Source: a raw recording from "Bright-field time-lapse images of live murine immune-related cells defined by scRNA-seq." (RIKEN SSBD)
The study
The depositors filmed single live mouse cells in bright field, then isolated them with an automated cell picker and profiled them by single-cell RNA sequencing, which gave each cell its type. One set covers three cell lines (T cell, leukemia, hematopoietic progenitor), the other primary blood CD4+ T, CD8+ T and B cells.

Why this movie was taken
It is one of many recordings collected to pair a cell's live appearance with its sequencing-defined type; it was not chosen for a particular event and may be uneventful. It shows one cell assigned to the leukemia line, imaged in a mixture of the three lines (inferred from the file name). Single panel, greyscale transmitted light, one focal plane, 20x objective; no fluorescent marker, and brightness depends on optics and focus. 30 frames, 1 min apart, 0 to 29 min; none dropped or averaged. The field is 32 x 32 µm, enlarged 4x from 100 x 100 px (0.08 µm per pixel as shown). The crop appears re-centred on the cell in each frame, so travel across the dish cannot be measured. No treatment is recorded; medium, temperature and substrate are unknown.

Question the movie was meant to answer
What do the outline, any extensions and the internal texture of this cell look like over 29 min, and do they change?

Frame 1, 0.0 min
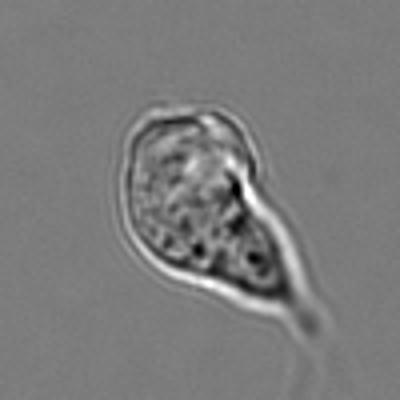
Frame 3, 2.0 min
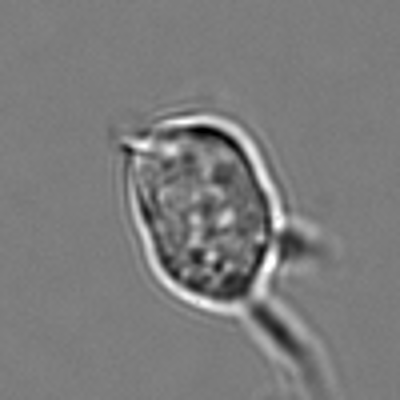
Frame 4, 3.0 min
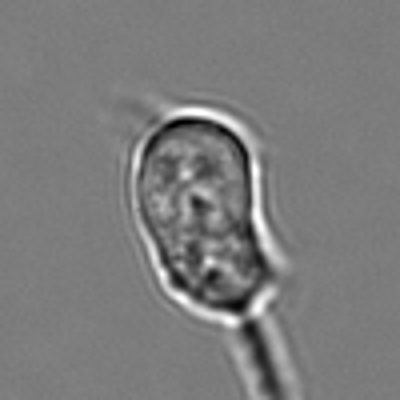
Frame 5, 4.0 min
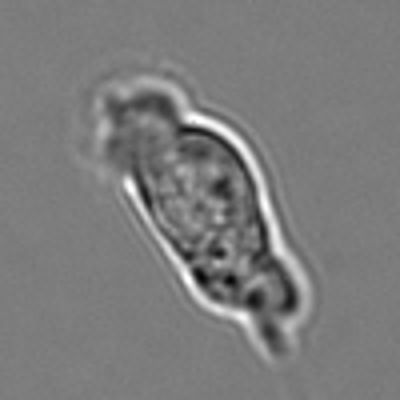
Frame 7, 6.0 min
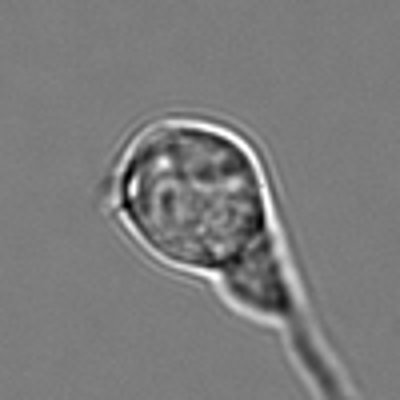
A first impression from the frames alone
One surface feature may travel the whole flank, from front lobe to rear pouch, in about 4 min. The frames show a flank indentation behind the front lobe (0 min), an indentation nearer the tail (1 min), a blurred flank projection (2 min), an open corner at the tail base (3 min) and a lobe beside the tail stub (4 min). By 5 min that region is a rounded rear compartment. Each is at or behind the previous one, roughly 10 µm in all by eye, or about 2-3 µm/min relative to the body. My notes linked these only pairwise. Established: lymphocytes can form constriction rings that stay fixed to the substrate while the body passes through, and cortex can flow rearward. Inference: either process could carry front membrane into the rear, and the feature may be a hidden measure of cell speed in a re-centred movie. Identity between frames is not proven.

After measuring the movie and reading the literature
A side bump lags as the cell advances
In one crawling mouse leukemia cell, a sideways bump stayed at nearly the same level in the dish for about two minutes while the body moved forward past it, so much of its backward slide is probably the cell's own advance; at the next minute the rear lobe in its place was moving with the cell.

This rests on one event in one cell, and one test went partly against it. From 2 to 3 min the feature held still along the direction of travel but shifted 1.5-2.0 um sideways with the body, so it fails a strict dish-fixed test on that step; from 3 to 4 min it passes. Faster imaging and adhesion or membrane labels, which the claim needs, are not available.

The first reader proposed that one surface feature slides down the flank of this crawling leukemia cell, from front lobe to rear pouch, and asked whether it is stationary in the dish. The crops are re-centred, which by itself would make any dish-fixed object appear to slide back. That can be undone: the faint background pattern registers all 29 steps. The pattern may belong to the camera, but a nearly immobile cell limits stage error to about 0.4 um per axis. There is no projection through depth or frame averaging in the record; one focal plane and one frame per minute could still join unrelated shapes.

In dish coordinates the body moved about 5.7 um from 2 to 4 min. The flank projection, open corner and lobe stayed near one level along that path, with up to 1.7 um of wander and 0-1 um net change. From 3 to 4 min the feature moved 0.7 um while the crop advanced 3.0 um; from 4 to 5 min it moved with the body. The site was blank before and after, which excludes debris.

The longer chain is weaker. The dent at 1 min may belong; the indentation at 0 min is about 4 um from it and should be dropped. Passage from front lobe to pouch is not shown.

The best explanation is a lateral protrusion that lags in place while the cell advances. That it adheres, that it is one structure throughout, and that its membrane enters the rear pouch are all untested. A ring fits poorly because the feature is one-sided; a free surface wave need not match cell speed; chance alignment remains a serious rival.

It was not seen to repeat in two other moving leukemia cells. There only 3% of outline patches were dish-fixed, against 8% in this movie, and more were body-fixed in all three. Three roundish cells lack it. The record reports nothing, and no paper was found.

The kinematics are known in Dictyostelium, where side bumps stay fixed to the substrate and reach the rear as the cell advances (PMC3212573; PMC3305346). What is left is one probable case in a mouse leukemia cell, an untested ending as a rear lobe, and a practical by-product: dish travel can be recovered from these crops.

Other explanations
(1) Unrelated outline features that happen to line up, about 25%. For: shape differs in every frame; the 2->3 min match has a sideways shift; only one of two steps is strictly dish-fixed. Against: three successive features lie near one dish level while the body moves 5.5 um along it.
(2) Rearward cortical flow or a surface wave not tied to the substrate, about 8%. For: also rearward relative to the body. Against: no reason to match the cell's own speed; non-adherent waves in Dictyostelium run at about 36 um/min.
(3) Substrate-fixed constriction ring, about 4%. Against: one-sided projection or lobe, no matching notch opposite at the same dish position.
(4) Cell roll or focus change, about 3%. For: the projection at 2 min is blurred, so off focus. Against: neither predicts one dish level.
(5) Debris or fibre, under 1%: site blank before and after.
(6) Registration or crop artefact, under 1%: closure and cross-movie null.

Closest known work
PMC3212573 (opened in passages), the nearest: in Dictyostelium, pseudopods convert to side bumps stationary relative to the substrate; because the cell moves forward they reach the rear after about 1 minute and are retracted. Same: lateral protrusion, nearly dish-fixed, ends at the rear. Different: organism and speed; here a rear lobe follows that is carried with the body. It also reports tail-attached cells whose bumps move rearward at about 13 um/min, which does not fit here.
PMC3305346 (opened in passages): curvature bumps at the sides of adherent Dictyostelium appear stationary relative to the surface; in non-adherent cells they travel at about 36 um/min. It cites similar stopping of waves at contacts in neutrophils. Same kinematics; no rear pouch in the passages read.
PMC9763939 (opened in passages): leukemic and lymphoma B cells crawl with uropods; no dish-fixed side feature in the passages read.
PMC2910478 (abstract only): some filopodia are stationary in migrating cells; less close.
Left as new: one probable example in a mouse leukemia cell, and the untested rear-lobe ending.

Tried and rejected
Concavity persistence and the outline-patch null did not show dish-fixed features as a habit of these cells; both are crude. The strict two-axis test failed for 2->3 min. In an earlier draft I called that sideways shift poorly constrained; it is stable across search windows and varies only from 19 to 25 px with patch size, so it is now counted against the reading. Free granule matching over the whole canvas gave implausible matches and was replaced by a local search. Outline corners alone did not separate projection from tail base, so kymograph strips were used. Searches for constriction rings found nothing fitting. The premise that dish travel cannot be measured was rejected.

